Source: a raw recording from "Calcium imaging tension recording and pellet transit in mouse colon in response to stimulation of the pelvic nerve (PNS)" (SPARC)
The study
The authors stimulate the pelvic nerve to determine its effects on colonic motility. Colons were excised from adult mice, flushed of contents and perfused with oxygenated Krebs-Ringers at 35 degrees.

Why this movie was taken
It is one of many recordings of the middle colon, made in mice with the calcium sensor in cholinergic neurons, nitrergic neurons or interstitial cells of Cajal; it was not chosen for what it shows and may be uneventful. Here GCaMP6f is in cholinergic myenteric neurons and GCaMP3 is widely expressed, muscle included. Both appear in one grey channel (brighter when calcium rises), so brightness alone does not tell neurons from other cells. The file name gives 20 Hz, 10 s stimulation; the onset is not clearly stated. "Fp75" may code sex and age, but this is not explained. Single widefield view, gamma 0.8, one contrast throughout. There are 479 frames, each the mean of 5, spanning about 120 s (about 0.25 s per frame) if 0.05 in the file name means seconds per raw frame. Averaging blurs faster events. Scale is uncertain; movement, focus shifts and bleaching are uncorrected and can alter brightness.

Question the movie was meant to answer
Do calcium signals or tissue movement in the middle colon change during the recording with pelvic nerve stimulation, and if so when, where and in which direction?

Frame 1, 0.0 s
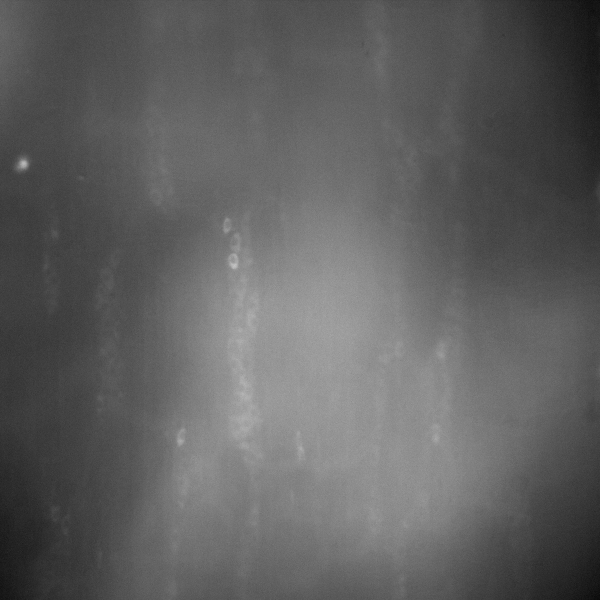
The myenteric plexus lies between the colon's circular and longitudinal muscle layers, and its ganglia appear here as roughly parallel strips of packed cell bodies. In mouse colon such ganglia usually run around the circumference, so the strips probably mark the circular muscle axis. Several cells, notably three at one end of the central ganglion, have bright rims and dark centres, as expected of neurons whose GCaMP stays out of the nucleus. They are probably cholinergic, though GCaMP3 in other cells prevents certainty. The diffuse glow between ganglia probably comes from muscle and out-of-focus tissue.

In other work, cholinergic motor neurons excite muscle through acetylcholine while nitrergic neurons relax it, and interstitial cells of Cajal help pace and relay these signals. Pelvic nerve parasympathetic fibres synapse on some myenteric neurons, which can spread the drive through interneurons. The experiment asks whether 20 Hz stimulation of that nerve recruits these neurons, raises muscle calcium or moves the wall.

The ganglia are faint, with only a few scattered somata standing out, so there is no sign of ganglion-wide activation. One frame cannot separate high calcium from strong sensor expression or better focus, so this serves only as a starting reference, not proof of rest.

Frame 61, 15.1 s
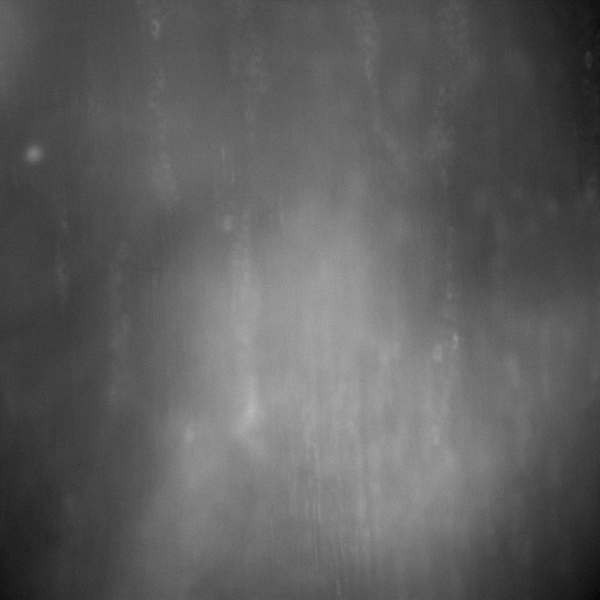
The colon's circular muscle is probably firing in regular brief bursts while the wall sways gently. By 5 s the ganglia have slid sideways, across their own long axis and so probably along the gut. They return by about 10 s, and at 15.1 s the outer ganglia on both sides lie slightly closer to the central one, which suggests slight longitudinal shortening, though tilt could look similar.

Slender streaks parallel to the ganglia brighten near 4 s, again near 10 s, and are building once more now, so the bursts come roughly six seconds apart. Their shape and orientation fit circular muscle cells, although interstitial cells of Cajal could contribute. In similar preparations, circular muscle and interstitial cell calcium rise together with small movements about ten times a minute, and the movements persist in tetrodotoxin (PMC11937701). Pacemaker-driven phasic activity is therefore the likeliest source.

One of the three rimmed neurons loses most of its signal by 2.5 s and stays dim when its ganglion sharpens near 10 s, so its calcium probably fell. Other neurons then light up separately for a few seconds each, which fits individual firing, and no ganglion brightens as a whole.

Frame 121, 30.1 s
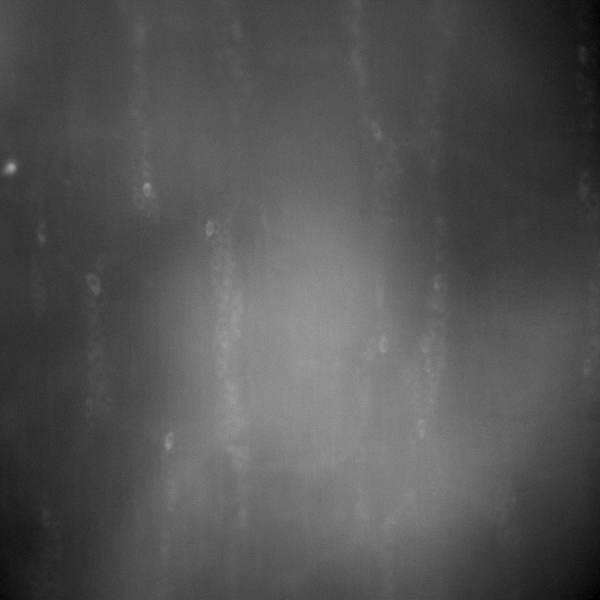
The circular muscle keeps its rhythm of brief bursts with quiet gaps, peaking near 16, 22 and 27.5 s. That spacing of just under six seconds matches the earlier bursts and strengthens the case for interstitial cell pacemaking, which needs no nerve input. The streaks appear around the lower central ganglion, shrink to a small patch at 25.1 s, spread between the central and neighbouring ganglia at 27.6 s, and vanish by 30.1 s. The changing site suggests that different muscle bundles join each burst.

The wall sways across the ganglia, and the outer ganglia lie slightly farther apart in the quiet frames at 20.1 and 30.1 s, consistent with brief longitudinal relaxation.

A cluster at the lower end of the central ganglion is bright at 17.6 s but dimmer at 20.1 s while still resolved, so local neuronal calcium probably fell. One neuron in a flanking ganglion switches on abruptly near 28.5 s and stays bright while its neighbours do not change, which favours firing over focus. Neurons are thus active one by one, out of step with each other, and no ganglion-wide surge has occurred.

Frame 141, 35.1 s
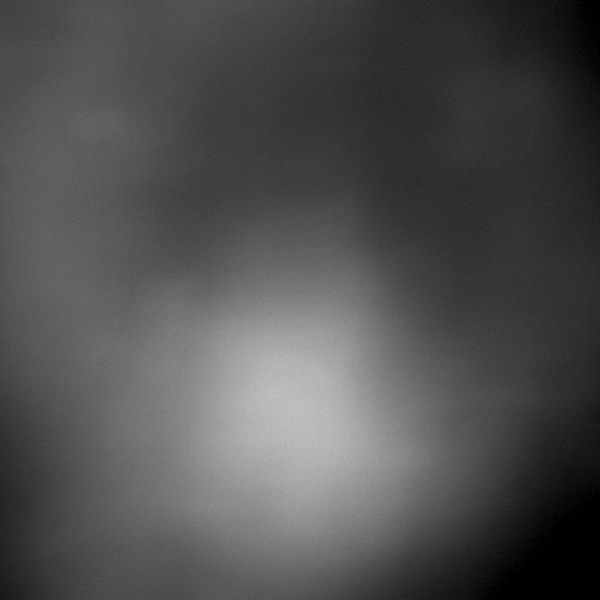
The colon wall is now being pulled strongly along the gut, probably by contraction of neighbouring colon. The ganglia drift together across their long axis from about 31 s, accelerate from 32.4 s, and by 35.1 s have moved roughly two fifths of the field's width. Their spacing is nearly unchanged at first, so the tissue is displaced rather than clearly shortened here. Between 33.4 and 34.4 s the wall leaves the focal plane, and at 35.1 s no ganglion or soma can be resolved.

Diffuse signal near the central ganglion gathers into a brighter patch by 33.4 s while some cells are still visible. The signal summed over the tissue then falls by about a tenth by 35.1 s, so this phase brings redistribution by lift or tilt rather than a general muscle calcium rise.

A few neurons stand out at 31.9 s, without a ganglion-wide surge. In other work, pelvic nerve stimulation starts a pre-contraction after about 2.5 s (PMC11937701). If this pull is nerve-driven, the stimulus probably began near 30 s, though nothing marks it and a spontaneous complex could start similarly.

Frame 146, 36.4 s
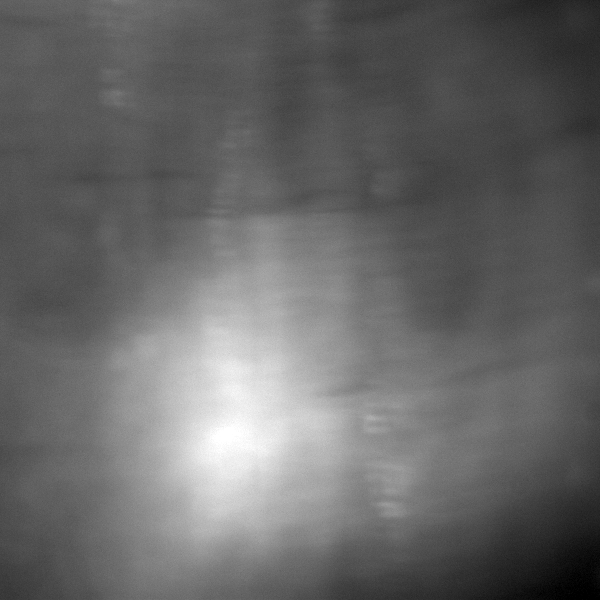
Calcium probably rises across the muscle of this region while its displacement along the gut is still under way. The signal summed over the tissue climbs by about a third between 35.1 and 36.4 s, and almost the whole field takes part, not only the bright patch. Refocusing sharpens cells but adds little to total signal, so widespread muscle activation is the likeliest cause. Longitudinal muscle may join first, as it does in spontaneous neurogenic contractions of mouse colon (PMC11937701), but faint bands parallel to the ganglia point to circular muscle as well. Wall lift or uneven illumination could still shape the brightest patch.

The wall is coming back toward the focal plane. Ganglion cells return by 35.9 s and are clearer by 36.4 s, though drawn out across the ganglion axis because they move during each averaged frame. Two cell clusters in separate ganglia slide the same way, more slowly in the last step, and keep their spacing, so the gut here is carried with no measurable local shortening.

The cell clusters reappear with focus, so they do not yet show neuronal firing.

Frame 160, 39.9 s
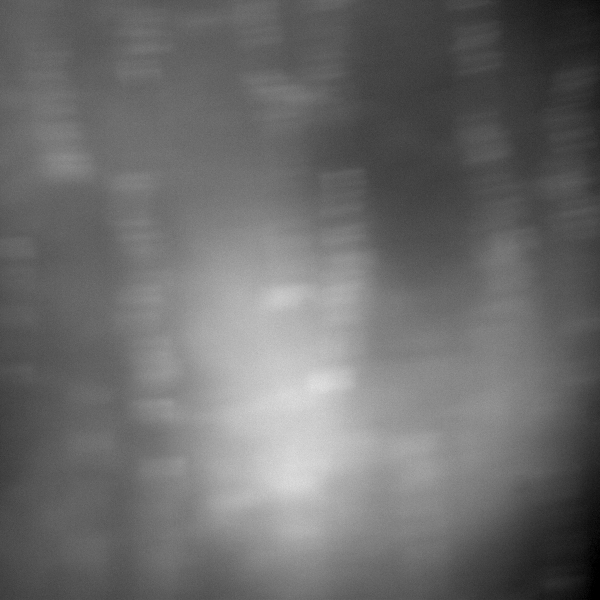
The colon wall reaches the turning point of its excursion and swings back, while muscle calcium across the field peaks and starts to fall. The ganglia have travelled about four fifths of the field's width when they stop near 37 s, then reverse along the gut and are fastest by 39.9 s. Neighbouring ganglia keep their spacing from 36.9 to 37.7 s, so the wall is carried without measurable local shortening, perhaps as contraction elsewhere relaxes or pulls it.

During the pause, slender cells parallel to the ganglia are brightest within the glow, which strengthens the case for circular muscle, although interstitial cells could contribute. The whole field is about half as bright again as before the movement at 38–39 s, too general for one bulge, and dims from 39.2 s. The central glow saturates at 38.2 s and travels less than the ganglia, so wall shape or light also sets its place.

Rimmed neurons are clear at 36.9 s, partly through focus. By 39.9 s cells in several ganglia remain bright although fast motion smears them into bars, which would dilute an unchanged signal. The plexus is probably starting to fire together.

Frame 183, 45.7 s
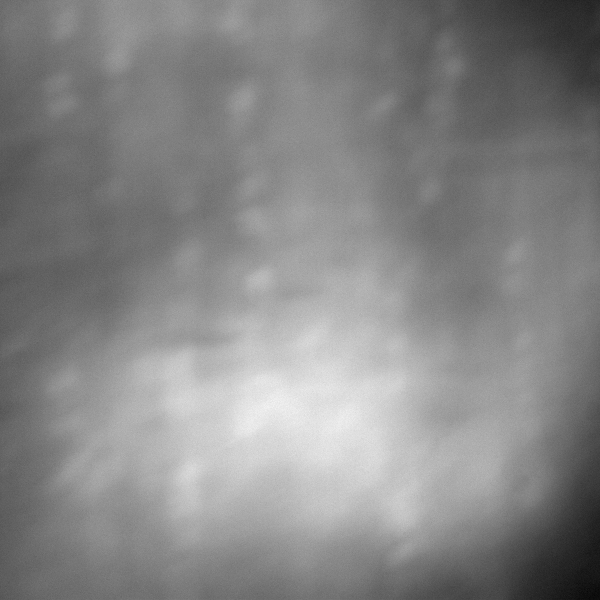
The cholinergic plexus fires together, and contraction of the local muscle follows. As the wall slows by 41.4 s, nearly every ganglion is bright along its length. Its cells stand out from the surrounding tissue three to four times more than at rest, and the thin nerve strands linking ganglia are bright too. Ganglia were equally well resolved earlier while dim, and the general glow is falling, so focus or spreading muscle signal cannot explain this. It is the plexus-wide surge expected when interneurons spread an excitatory drive, whether from the pelvic nerve or from a spontaneous complex.

The tissue then moves obliquely, fastest from 42.7 to 43.7 s, and keeps going along the ganglia by about a third of the field's width, as circular muscle pull would produce. Neuronal cells are still bright at 44.4 s.

At 44.9 s the signal jumps by about a quarter everywhere within one frame, and keeps climbing, which marks widespread muscle calcium entry. Neighbouring ganglia held their spacing until 44.7 s and now begin to close up, so the gut is shortening here. The glow keeps its place, so light or wall shape still sets its outline.

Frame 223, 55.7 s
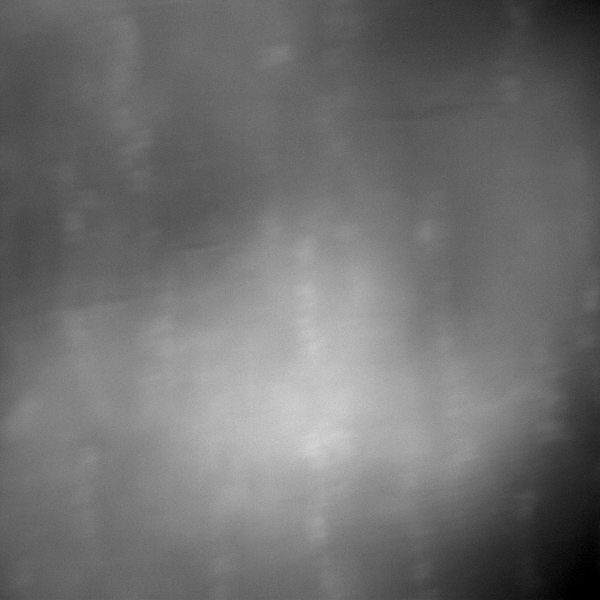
The colon muscle contracts strongly here and then begins to relax. Signal over the whole field averages about three quarters above its earlier resting level and peaks near 48.7 s. It pulses from frame to frame, roughly every 0.75 s, though faster pulses could be aliased. Ganglia and the tissue between them close up along the gut by about a fifth by 48 s, so this is local longitudinal shortening, not only carriage. The wall stays displaced along the circular muscle axis until 53 s and barely moves, as in a sustained contraction.

Fine fibres parallel to the ganglia appear at 47.4 s. By 49.0 s ring-like cells and thin, dark, branching lines, perhaps vessels, have replaced them, so another layer, possibly submucosa or the serosal surface, is in focus. The rings cannot be read as myenteric firing. Signal stays high as layers change, so one layer's focus does not explain it.

Striated muscle and plexus return by 52.5 s. From 52.7 to 55.2 s the signal falls by about a fifth and the ganglia spread apart by about a sixth, while ganglion cells dim: muscle calcium falls and the wall lengthens. By 55.7 s cells smear across the ganglion axis as a new slide begins.

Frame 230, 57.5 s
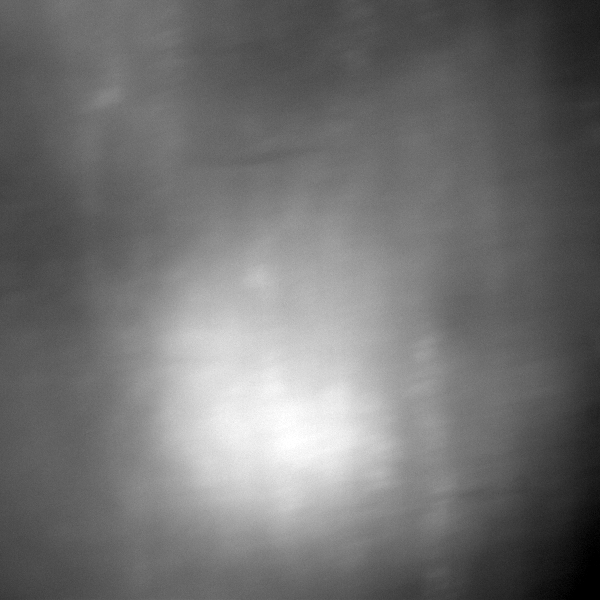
The colon wall is carried steadily along the gut while calcium probably remains high in the circular muscle between the central ganglion and its neighbour. Two small cell clusters, one in the central region and one nearer the edge, slide together across the ganglion axis at almost constant speed, with slight drift back along it as the circumferential displacement unwinds. Their spacing hardly changes, so this is transport without measurable local shortening, probably pulled by adjacent colon.

The glow gathers by 56.0 s into a column parallel to the ganglia and brightens strongly by 56.7 s. The tissue on both flanks darkens, and the total signal barely changes, still about a third above its resting level. Its leading edge first travels almost as fast as the tissue, which fits an active bundle of circular muscle outlasting the general contraction. It then stalls from about 57.0 s and rounds out as tissue slides through, so a bulge that concentrates the light could do the same.

The central ganglion loses its resolved cells early, so whether its neurons still fire cannot be judged, and the glow is too broad to be one ganglion.

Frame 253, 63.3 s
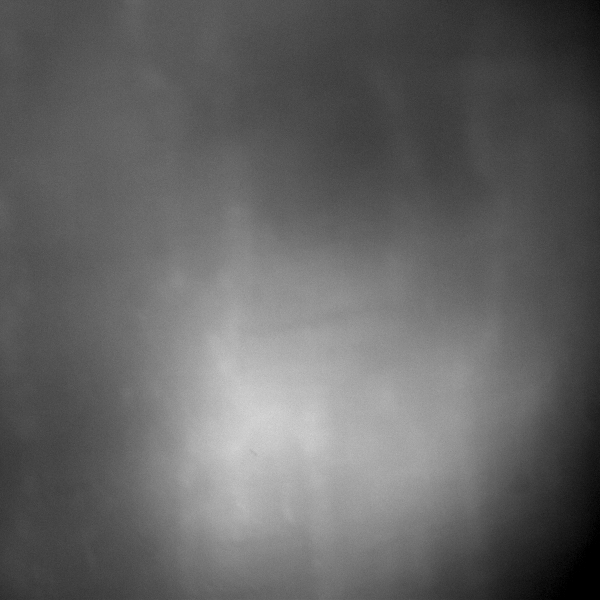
The colon wall swings back along the gut while its circumferential displacement unwinds, probably as the circular muscle relaxes. The slide across the ganglia slows by 58.5 s, turns near 59.5 s and reverses. Along the ganglion axis the tissue moves back by about a quarter of the field's width over these six seconds, undoing much of the shift made as the contraction began. A bright neuron and cells in the adjacent ganglion keep nearly the same spacing through 60.3 s, so local longitudinal shortening is not evident.

Circular muscle calcium is probably still high beside this neuron's ganglion at 59.5–60.3 s, where fine striations run within a bright column. The column's edge follows the ganglion sideways as it reverses, which favours an active bundle over light fixed in place. After 61.3 s the signal dims and spreads past the ganglion, perhaps as the bundle relaxes, but defocus could redistribute it too, and by 63.3 s no cells are resolved. The total signal still flickers and has lost part of its height.

During the pause several ganglia are clear and only single neurons stand out, so the plexus-wide firing seen near 41 s is over.

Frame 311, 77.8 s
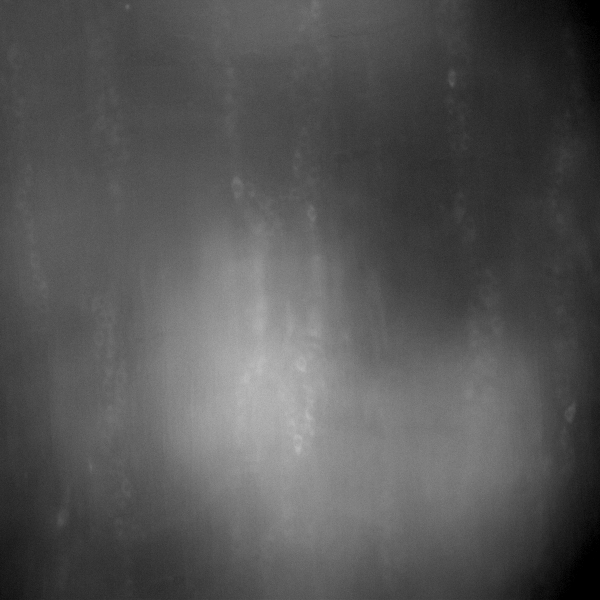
The colon wall recovers to a smaller, slower sway as its muscle calcium returns to the level before the contraction. The signal summed over the tissue falls by about a sixth between 63.3 and 67.8 s and then levels off, and by about 67 s the tissue has regained its position along the circular muscle axis, though it rests displaced along the gut. Full unwinding and loss of signal together fit relaxation.

The plexus returns to focus by 68.0 s, slides sideways across the ganglia by 70.5 s, stays displaced at 73.1 s and is back by 75.3 s. The remaining glow keeps its lobes and the dark notch between them as ganglia slide past, so uneven light or a lasting bulge probably sets much of its shape.

Fine streaks parallel to the ganglia are better candidates for circular muscle calcium. They flank the central ganglion at 75.3 s, with a small rise in total signal, and fade by 77.8 s although its rimmed neurons stay resolved. This suggests that brief phasic bursts have resumed, unless focus shifted slightly from muscle to plexus.

Single neurons stand out in several ganglia as focus improves, and their ganglia stay dim.

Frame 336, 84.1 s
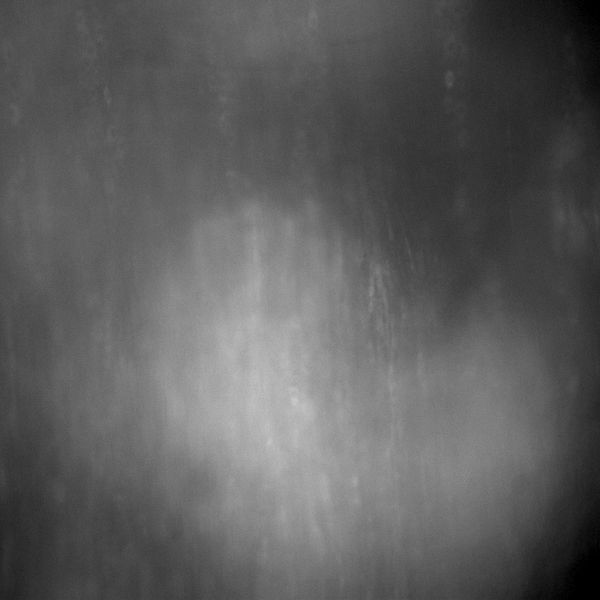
Circular muscle probably fires in brief bursts again during a small, slow sway, most visibly at the end of this interval. Streaks parallel to the ganglia appear beside the central ganglion at 79.8 s while its rimmed neurons are still resolved, and weaken by 82.1 s. At 84.1 s a denser set of slender strands stands out between this ganglion and its neighbour, with others beneath the central ganglion. Their beaded, slightly fanned form fits muscle cells or interstitial cells lying among them. The central neurons blur at the same time, so a shift of focus into muscle could also produce this second set.

The wall sways across the ganglia by 78.8 s and returns by 82.1 s. Cells at the lower central ganglion then move along its axis more than a neuron in the neighbouring ganglion does, suggesting local circumferential shortening or tilt, though blur makes cell identity uncertain.

The broad glow keeps its place and lobes, again favouring uneven light or a bulge. No ganglion-wide surge or stimulus onset is evident.

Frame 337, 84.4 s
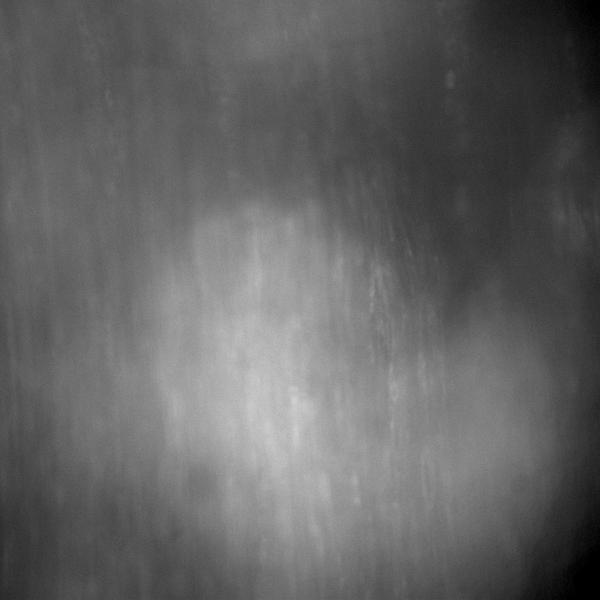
Muscle calcium probably rises abruptly across most of this region, as in one synchronous twitch. The summed signal gains about a twelfth in this single quarter-second step, and it rises over roughly three quarters of the field, most on the central ganglion's far side and around it. A slow, smaller rise had begun about a second earlier. The beaded strands at 84.1 s stay in place, but more of them stand out farther along the ganglion and toward its neighbour, which fits more circular muscle cells joining in. Interstitial cells could contribute. The strands are sharp and a neuron in the neighbouring ganglion barely changes, so a focus shift would not explain a gain in total signal.

Bright spots near the lower central ganglion are drawn into bars along its axis, and cells in the ganglia beyond blur. The wall is starting to move along the circular muscle axis as the signal rises, which suggests local circumferential shortening or tilt. The streaks on that side are largely motion smear, but the brightening there is not, because smear cannot add signal. Neuronal firing cannot be judged.

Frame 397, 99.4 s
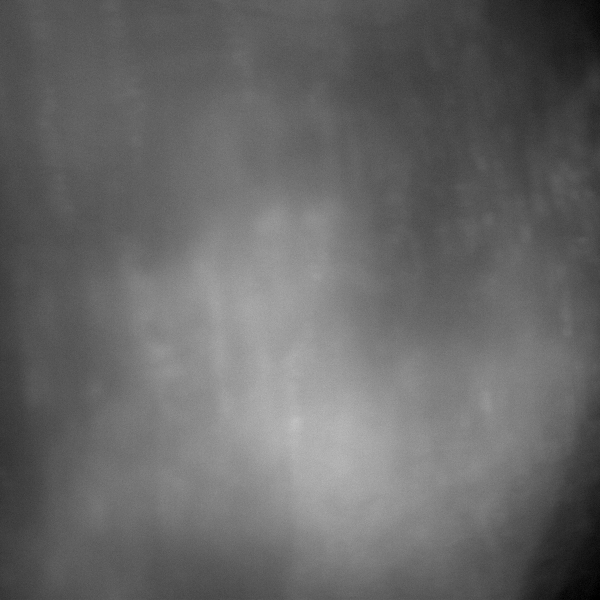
The colon muscle fires several brief twitches, then the wall bends and partly recovers. The calcium rise seen at 84.4 s peaks at 84.6 s and is gone by 85.4 s, with a quick movement as it fades, so this was a twitch of about a second. Smaller signal rises follow at 87.6–88 and 88.6 s, the last with a fast lateral displacement. Repeated short muscle spikes of this kind suggest that excitation is returning, spontaneously or by nerve drive.

Focus is lost around 89 s. By 91.9 s fine fibres run obliquely to the former ganglion axis, and the glow is compact, bright and sharp-edged. By 94.4 s the strands again run mostly along that axis, fanning beyond the neighbouring ganglion. The tissue is displaced by about a quarter of the field's width and returns over some seconds, well short of the first great excursion, but with visible twisting or folding. The glow changes outline as the wall deforms, which favours a bulge over fixed light.

Streaks are clear on the outer flank at 94.4 s, then mainly within the glow at 96.9 s. Different circular muscle bundles may be firing, but a shifting focal plane could do this too. By 99.4 s cells are blurred, and neuronal firing is unreadable.

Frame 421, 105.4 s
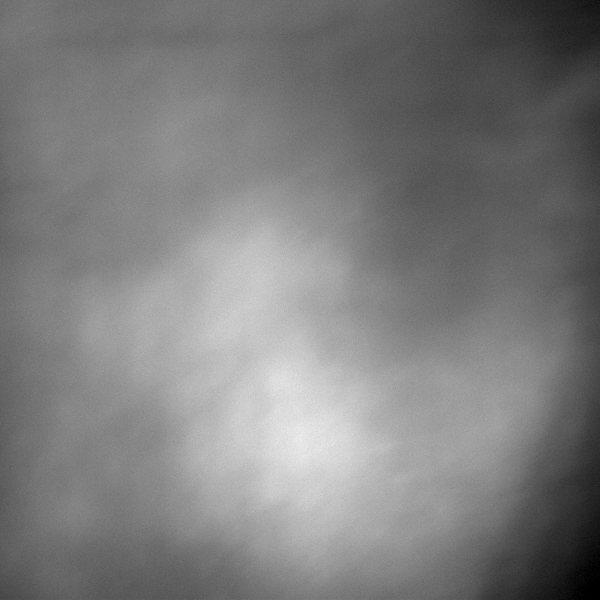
The colon wall settles briefly, then muscle calcium rises widely again as another forceful movement begins. From 99.4 to 101.4 s, ganglion cells slide slowly across the ganglion axis as they sharpen, then nearly stop until 103.4 s. Two cell groups in the flank keep almost the same spacing, so local longitudinal shortening is not evident in the pause. Slender streaks appear within the glow at 101.4 s and on the outer flank at 102.4 s; they may be firing circular muscle cells, but refocusing could also reveal them.

The summed signal then rises in steps, at 104.2 s and more strongly at 105.4 s, when it is about a quarter above its level in the pause over most of the tissue. By 104.4 s detail smears across the ganglia, and by 105.4 s obliquely, so the wall moves as the muscle fires. Motion blur cannot add average signal, so repeated muscle calcium pulses are likely. The glow's lobes and notch stay roughly in place, so wall thickness or light still shapes the pattern.

Single cells stand out during the pause, and no plexus-wide brightening is seen before this contraction, though blur could hide one.

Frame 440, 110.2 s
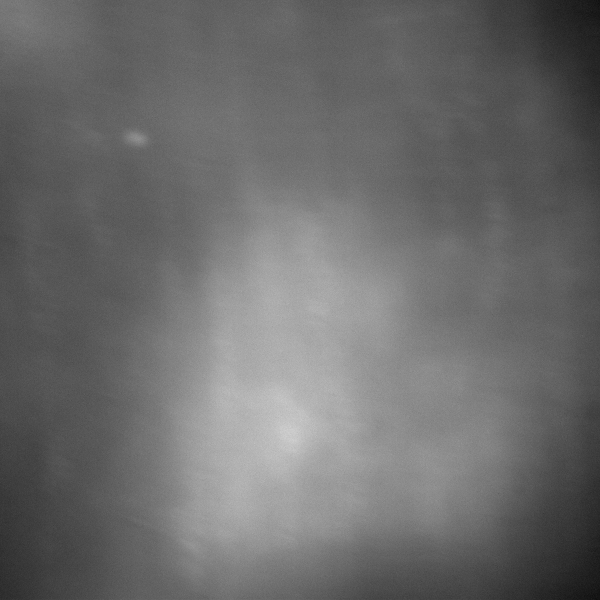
The circular muscle fires in a train of synchronous calcium pulses while the wall pauses and is then carried along the gut. The summed signal peaks near 106.2, 107.2, 108.2 and 109.0 s, about once a second. Each of the first two pulses lifts nearly the whole field by some 15%, then fades within half a second. Such rhythm across separate bundles fits muscle spiking together during a contraction, and its spread is too wide for one bulge. Averaging may hide a faster rhythm.

By 106.2 s the oblique smear has cleared and fine muscle striations run along the ganglion axis across most of the tissue, so the earlier twist was brief or only oblique motion. Slender cells within the glow are brightest then. By 106.9 s many have dimmed while nearby striations stay sharp, which is the trough between two pulses.

Striations are lost by 107.9 s. From 108.7 s a small bright spot of uncertain depth enters and slides steadily across the ganglion axis. The glow's brightest patch follows at roughly half that speed, so a bulge or uneven light shapes it. The trailing flank darkens and the pulses fade by 110 s, consistent with relaxation. No ganglion can be read for firing.

